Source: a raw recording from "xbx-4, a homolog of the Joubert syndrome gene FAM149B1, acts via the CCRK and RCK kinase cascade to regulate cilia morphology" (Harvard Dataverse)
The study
The authors study XBX-4, the worm homolog of the Joubert syndrome protein FAM149B1, in sensory cilia. They filmed GFP-tagged XBX-4 in amphid, phasmid and AWA cilia of wild-type and dyf-18 mutant worms, to make kymographs and measure particle velocities. All deposited recordings are included, used or discarded, so particle movement should not be assumed.

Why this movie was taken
It is one of the recordings of AWA olfactory neuron cilia, in the head of a live dyf-18(ok200) mutant; DYF-18 is the worm CCRK kinase. Grey is XBX-4::GFP from a gpa-4-derived AWA promoter (promoter and tag order inferred from the file name). Dendrites and tissue autofluorescence may also appear. Single panel, single plane, 488 nm, 512 x 512 px at 0.133 µm per pixel (about 68 µm across). 317 frames, 0.302 s apart, 0 to 95.5 s; each averages 3 raw frames. Contrast is fixed (gamma 0.52), bright spots may clip, and bleaching is uncorrected. The stack was probably motion-aligned, so moving black edges, jumps or rotations may be artefacts. No stimulus is recorded; age, immobilisation and orientation are unknown. No clock or labels.

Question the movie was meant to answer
Where is XBX-4::GFP in AWA cilia of this mutant, and does any of it move along them?

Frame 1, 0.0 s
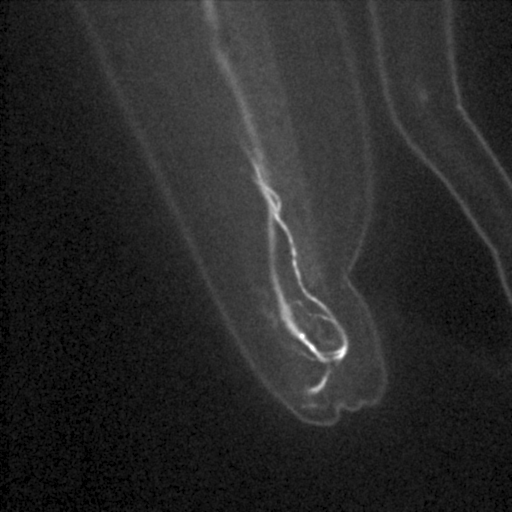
This is the nose of a live dyf-18 mutant, its cuticle faintly autofluorescent, with another stretch of worm alongside. In wild type, each of the paired AWA olfactory neurons sends a dendrite to the nose that ends in a highly branched cilium embedded in sheath glia, where receptors such as ODR-10 detect diacetyl. Kinesin-2 motors carry intraflagellar transport trains outward and dynein returns them. DYF-18/CCRK acts with the kinase DYF-5/MAK to restrain axonemal microtubules; earlier work found that losing either leaves AWA cilia overlong and poorly branched. The experiment asks where XBX-4::GFP sits without DYF-18, and whether it travels.

XBX-4 is abundant at the dendrite's end and fills long filaments rather than a compact tree. The dimmer, smoother process swelling near the nose is probably the distal dendrite and cilium base. From there a filament seems to hairpin and run roughly 20 µm back along the dendrite, ending near a small loop, as an overgrown cilium might; overlap with the contralateral AWA is an alternative. Only a few faint fine strands suggest branches, and a short segment reaches toward the nose tip. XBX-4 is uneven, with one bright punctum and beads along the returning filament. These could be transport particles, static accumulations or varicosities; one frame cannot tell.

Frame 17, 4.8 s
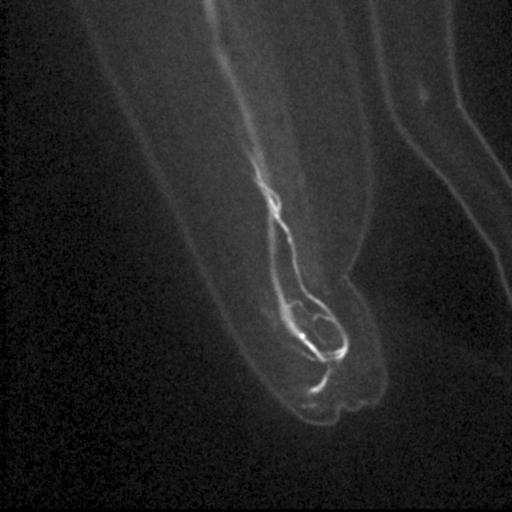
XBX-4 is being carried outward along a cilium whose overall shape stays put. In the returning filament, beads travel away from the hairpin bend toward the small loop at about 1.7 µm/s, so the dotted middle seen at the start has moved on and brighter material now lies nearer the loop. Steady movement along a fixed path fits intraflagellar transport better than varicosities or a focus change. In other worm cilia, trains move out at roughly 0.8 µm/s near the base and 1.2 µm/s farther along (PMC3112216), so this traffic is fast; the motor itself is not seen.

The brightest punctum, by contrast, does not move. Slower beads, at about 0.7 µm/s, leave it along the tapered process, while none can be resolved in the dendrite behind it. It therefore probably lies at the cilium base, where cargo is loaded, though no basal marker confirms that. Beads also run along the nose-tip segment toward its tip, so that segment behaves like a ciliary process too.

Inside the hairpin, two fine curled strands change shape from moment to moment, and one stays anchored on the filament. This supports some remaining branching, with flexing rather than growth.

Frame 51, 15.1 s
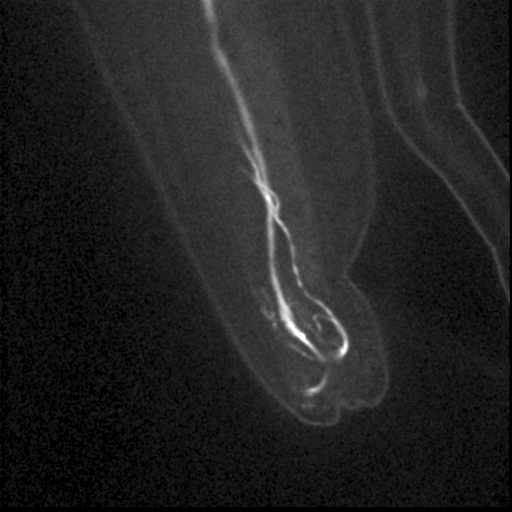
XBX-4 now travels both ways in the returning filament. Beads keep leaving the bend for the small loop at about 1.7 µm/s, and from about 7 s a few bright ones come back from the loop toward the nose at 2.1–2.3 µm/s, crossing the outgoing ones. Faster inward than outward movement fits dynein-driven return of trains that kinesin-2 carried out, so both arms of intraflagellar transport appear to work without DYF-18.

Between 12.4 and 13.3 s the focal plane shifts within the head, so the abrupt brightening of the dendrite and its distal swelling is not new XBX-4 arriving. The new depth shows more of the cilium: short curled strands beside the swelling, a hooked strand inside the hairpin, and fine filaments running past the small loop. Particles move along one of these, away from the nose, so the cilium does not end at that loop. Overlong processes with sparse branches fit loss of DYF-18, although some may belong to the contralateral AWA.

The stationary punctum keeps its place and brightness. It stands out less only because the swelling behind it has come into focus, and beads still start from it, which keeps it the best candidate for the cilium base.

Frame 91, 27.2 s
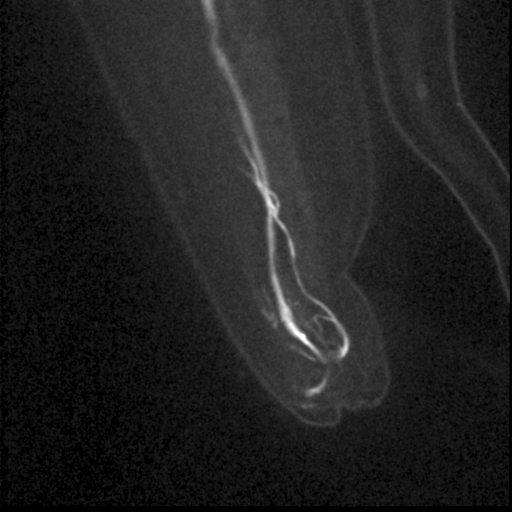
XBX-4 trains keep streaming out along the returning filament in steady focus, passing its middle about every two seconds at roughly 1.7 µm/s. The patches that seem to reshuffle are successive trains, each running from the bend to the small loop in a straight, constant-speed course; one particle coming the other way reaches the bend side by about 17.6 s. Nearer the base the trains are slower, about 0.7 µm/s in the tapered process and 1 µm/s around the bend. A change of pace like this occurs in other worm cilia where kinesin-II hands over to faster OSM-3 (PMC3112216), and it may do so here, though a process tilted out of the plane would also look slower.

The punctum on the swelling, the hairpin bend and the nose-tip segment stay in place, but only as structures: XBX-4 passes through the bend, and along the segment toward the nose tip.

The fine strands inside the hairpin change shape within about half a second, too fast for growth. One stays joined to the filament at the same point throughout, and bright spots appear to pass onto it from the filament, so it is very probably a side branch that flexes, and residual branching survives without DYF-18.

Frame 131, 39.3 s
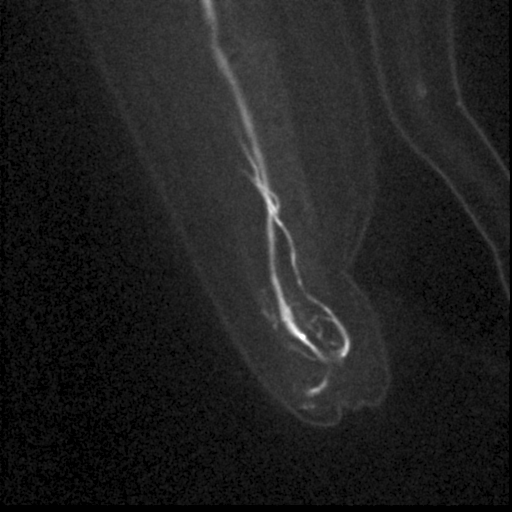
XBX-4 continues to leave the cilium base in trains, which run out along the returning filament at about 1.6–1.8 µm/s while its path hardly changes. The continuous bright length in mid-filament was several trains close together; by 35.4 s they are spaced out, and the short bright stretch now lying closer to the nose is another outgoing train partway along. Its position shows only how far it has travelled, not retrograde movement. The dendrite shows no comparable traffic, so the movement belongs to the cilium and is not a flicker of the whole image.

XBX-4 also stays concentrated at the punctum on the swelling. Trains keep emerging just beyond it, so it behaves like a persistent pool at the cilium base, although a thicker or end-on process could add to its brightness.

The fine strands inside the hairpin pass from arch to hook to open curve and back with no net extension. One end stays fixed on the filament while the free part sweeps about, so this is a flexing side branch rather than an overlapping process, perhaps nudged by surrounding tissue or swinging slightly out of the focal plane.

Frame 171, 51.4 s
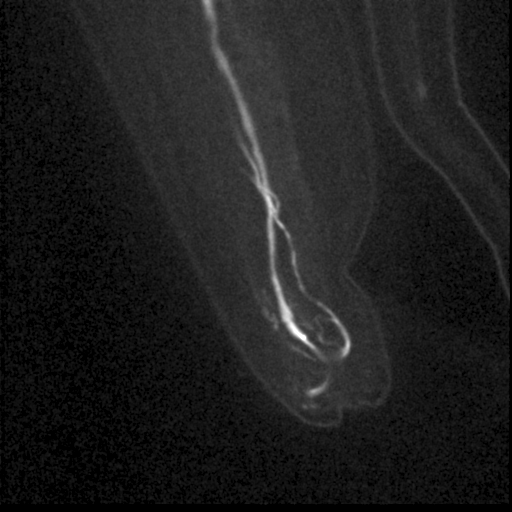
XBX-4 is caught returning as well as leaving. From about 39.5 to 44.3 s a bright particle runs from the small loop back toward the nose at about 2.4 µm/s and crosses an outgoing train in mid-filament, which accounts for part of the brightness there at about 43 s; another return starts near 49.5 s. Outgoing trains keep passing, roughly every two seconds. The thinner, dimmer filament now seen is therefore not a halt in traffic: it has faded about as much as the autofluorescent tissue, so bleaching explains most of it.

A second focal shift, at 47.2–47.8 s, abruptly brightens the dendrite and swelling by about a quarter. As at 13 s, this is a change of depth and not delivery of XBX-4, and it may also take a little light from the filament.

The concentrated XBX-4 at the punctum keeps its place across this shift, and trains still begin just beyond it, so it is a standing pool or one whose turnover is balanced.

The fine strands inside the hairpin keep changing shape without net extension, pivoting on a fixed junction with the filament, which again favours flexing over growth.

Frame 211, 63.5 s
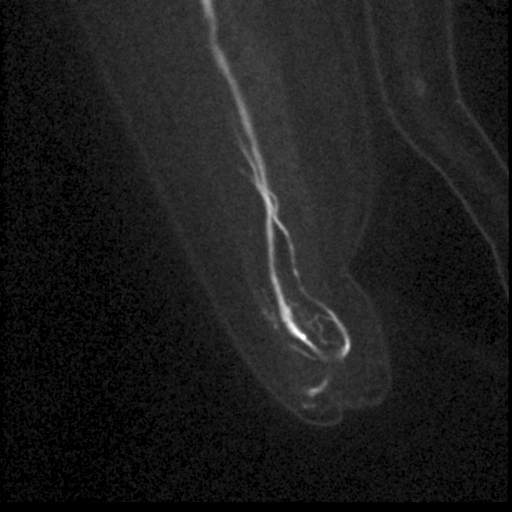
XBX-4 passes along the returning filament as a procession of trains of unequal brightness. One especially bright train, among the beads at 53.5 s, runs the whole visible filament at about 1.6 µm/s and is close to the small loop by 57.4 s; the middle looks smooth then because only dim trains follow it. The short bright stretch at 59.5 s and the beads at 61.3 and 63.5 s are later trains, and near 63 s a particle starts back from the loop toward the nose. Traffic along this cilium is thus continuous, with gaps of only about three seconds, although DYF-18 is absent. The gradual dimming underneath matches bleaching.

The concentrated XBX-4 at the punctum and the hairpin bend keep their places while trains pass through the bend, so a mobile fraction moves out of a persistent basal pool.

The fine strands inside the hairpin still flex between hook and zigzag without net growth. Bright spots travel along the nose-tip segment toward its tip, so the fading and return of its inner end probably reflects passing trains as well as slight nose movement, rather than remodelling of the cilium.

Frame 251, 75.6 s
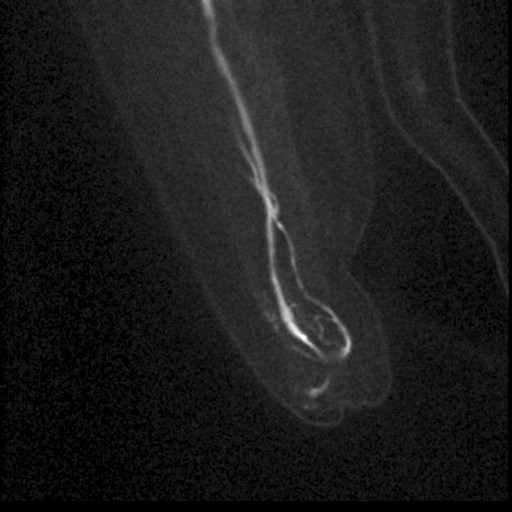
XBX-4 moves through the returning filament in both directions. The short bright stretch in its middle at 65.6 s lies on the path of a particle coming back from the small loop toward the nose at about 2.5 µm/s, from 63 s to nearly 67 s. The beads at 69.5 s and the patches at 73.4 s are outgoing trains, and the bead close to the loop at 75.6 s is one of them arriving, at about 1.7 µm/s. The middle therefore brightens and dims because trains of different sizes pass through it, about one every two seconds, and not because the filament drains and refills. With outward and return runs on the same path at different speeds, kinesin-driven and dynein-driven intraflagellar transport is the likely cause, though neither motor is labelled.

XBX-4 at the punctum and the hairpin bend stays put as a structure while trains leave the one and cross the other, so the basal pool is not visibly depleted by them.

The fine strands inside the hairpin still flex about a fixed junction with the filament, without net extension. No abrupt change of depth occurs here, so the flexing is not simply a refocusing of the whole nose.

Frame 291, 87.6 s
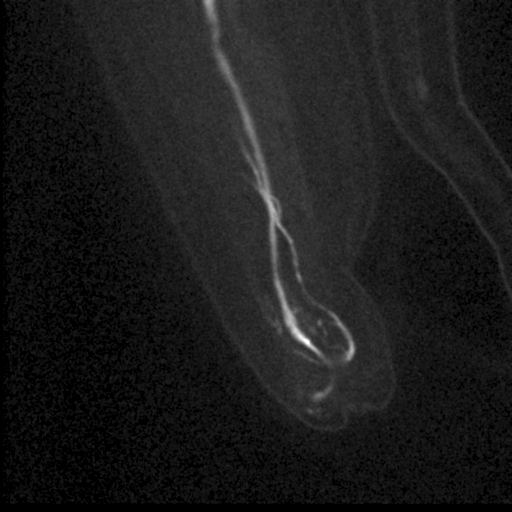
XBX-4 still travels out through the returning filament in trains, at about 1.7 µm/s and away from the nose. The train close to the small loop at 75.6 s has passed on; the beads in mid-filament from 79.5 to 83.7 s are its followers, and the bead partway along the filament now is a newer train still on its way to the loop. Their successive positions are different trains seen at different stages, not one particle moving nose-ward. Bleaching has left them fainter.

From about 83 s the nose itself begins to twitch by up to roughly 0.6 µm relative to the dendrite, so brief changes in the bend and nearby processes are partly movement of the animal.

The short nose-tip segment now appears as a longer curve, reaching almost to where the tapered process meets the hairpin. Until the twitching starts, trains run along it from that inner end to its tip. It is therefore probably a branch of this cilium, shown more fully by the head's movement rather than by growth.

The fine inner strands pass from zigzag to arch to hook, and now show only as small fragments, consistent with flexing out of the focal plane. XBX-4 at the punctum remains concentrated in the same place.

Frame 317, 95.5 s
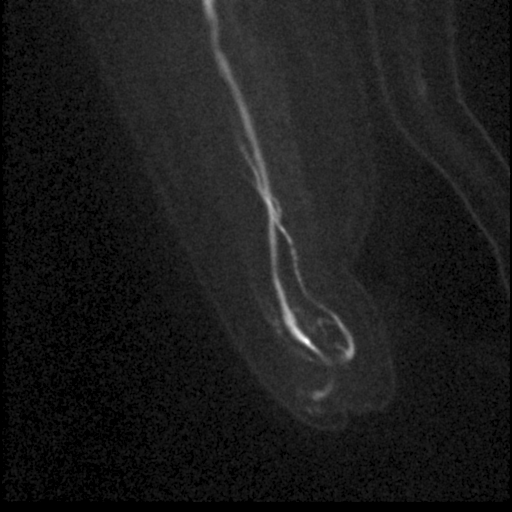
XBX-4 trains are still leaving along the returning filament as the recording ends. The bead seen partway along at 87.6 s reaches the small loop by about 92 s at 1.8 µm/s. A following train is in mid-filament at 92.8 s, farther along at 94.3 s and near the loop at 95.5 s, with several small beads behind it. XBX-4 therefore enters this cilium and is carried along it without DYF-18, at much the same speed as at the start, probably by intraflagellar transport.

The nose keeps twitching relative to the dendrite, which blurs the bend and makes traffic near the base harder to follow.

The fine inner strands go from fragments to zigzag, hook and small loop. At 94.3 s a longer curve reaches toward the hairpin bend, where a short spur remains at 95.5 s. Their attachment to the filament still shows in nearly every frame, so these are side branches that flex rather than grow.

The nose-tip segment's inner end has faded again, as the moving nose carries it through the focal plane. The XBX-4 pool at the punctum persists.

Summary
AWA normally ends in a branched olfactory cilium, built and supplied by intraflagellar transport. In other work, DYF-18 helps restrain axonemal growth. In this dyf-18 mutant, XBX-4 fills the distal dendrite, a swelling with a bright punctum near the nose, and a long filament. The filament hairpins and runs about 20 µm back along the dendrite, with finer processes continuing past a small loop and only sparse side branches.

XBX-4 moves along this filament from start to finish. Trains emerge just beyond the punctum at about 0.7 µm/s, round the bend at about 1 µm/s and run out toward the loop at 1.6–1.9 µm/s, roughly 30 per minute with gaps of a few seconds. At least five brighter particles return toward the nose at 2.1–2.6 µm/s (about 7–12, 11–18, 39–44, 49–52 and 63–67 s). The dendrite shows no resolvable trains. Focal shifts at 12.4–13.3 s and 47.2–47.8 s brighten the dendrite and swelling without delivering XBX-4, the filament dims much as expected from bleaching, and the nose twitches from about 83 s. The strands inside the hairpin flex throughout without net growth.

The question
The movie answers both parts for this animal. XBX-4 is in the distal dendrite and swelling, concentrated at one punctum, and throughout long processes that are most likely the AWA cilium. It clearly moves in them, mostly outward from the punctum and occasionally back, and also toward the tip of the short nose-tip segment. Directed, constant-speed, two-way movement makes intraflagellar transport very probable, though no motor or train component is labelled. Speeds are projected onto one plane, so true speeds may be higher. No basal or axonemal marker separates cilium from dendrite, and the contralateral AWA could contribute some strands. One mutant animal cannot show how DYF-18 changes localization or transport. By eye, one wild-type recording of the set shows a short, thick branching cilium, and another dyf-18 recording shows a long process running back along the dendrite, so the shape fits the mutant.

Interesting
First, outgoing trains speed up from about 0.7 to 1.7 µm/s. In other worm cilia, kinesin-II and OSM-3 together move trains at about 0.8 µm/s and OSM-3 alone at about 1.2 µm/s (PMC3112216), so a handover between motors could explain the change, and the distal speed is unusually high. Foreshortening near the bend could contribute. I am sure of the speeds in the plane, less of the cause. Imaging both kinesins with XBX-4, in three dimensions, would test it.

Second, the punctum stays put while trains start just beyond it. It is probably a pool at the cilium base that loads transport, with fair confidence. Photobleaching it, with a transition-zone marker and a volume-filling fluorophore, would separate loading, retention and thickness.

Third, at least one strand inside the hairpin stays joined to the filament, changes shape within half a second and seems to receive XBX-4 from it. In wild-type AWA, a core transport protein was seen moving in the stalk but very rarely in thin branches (PMC11593760). I am fairly sure that it is a flexing side branch, less sure what moves it or whether XBX-4 runs along it. Fast volumetric imaging with a membrane marker would test this.

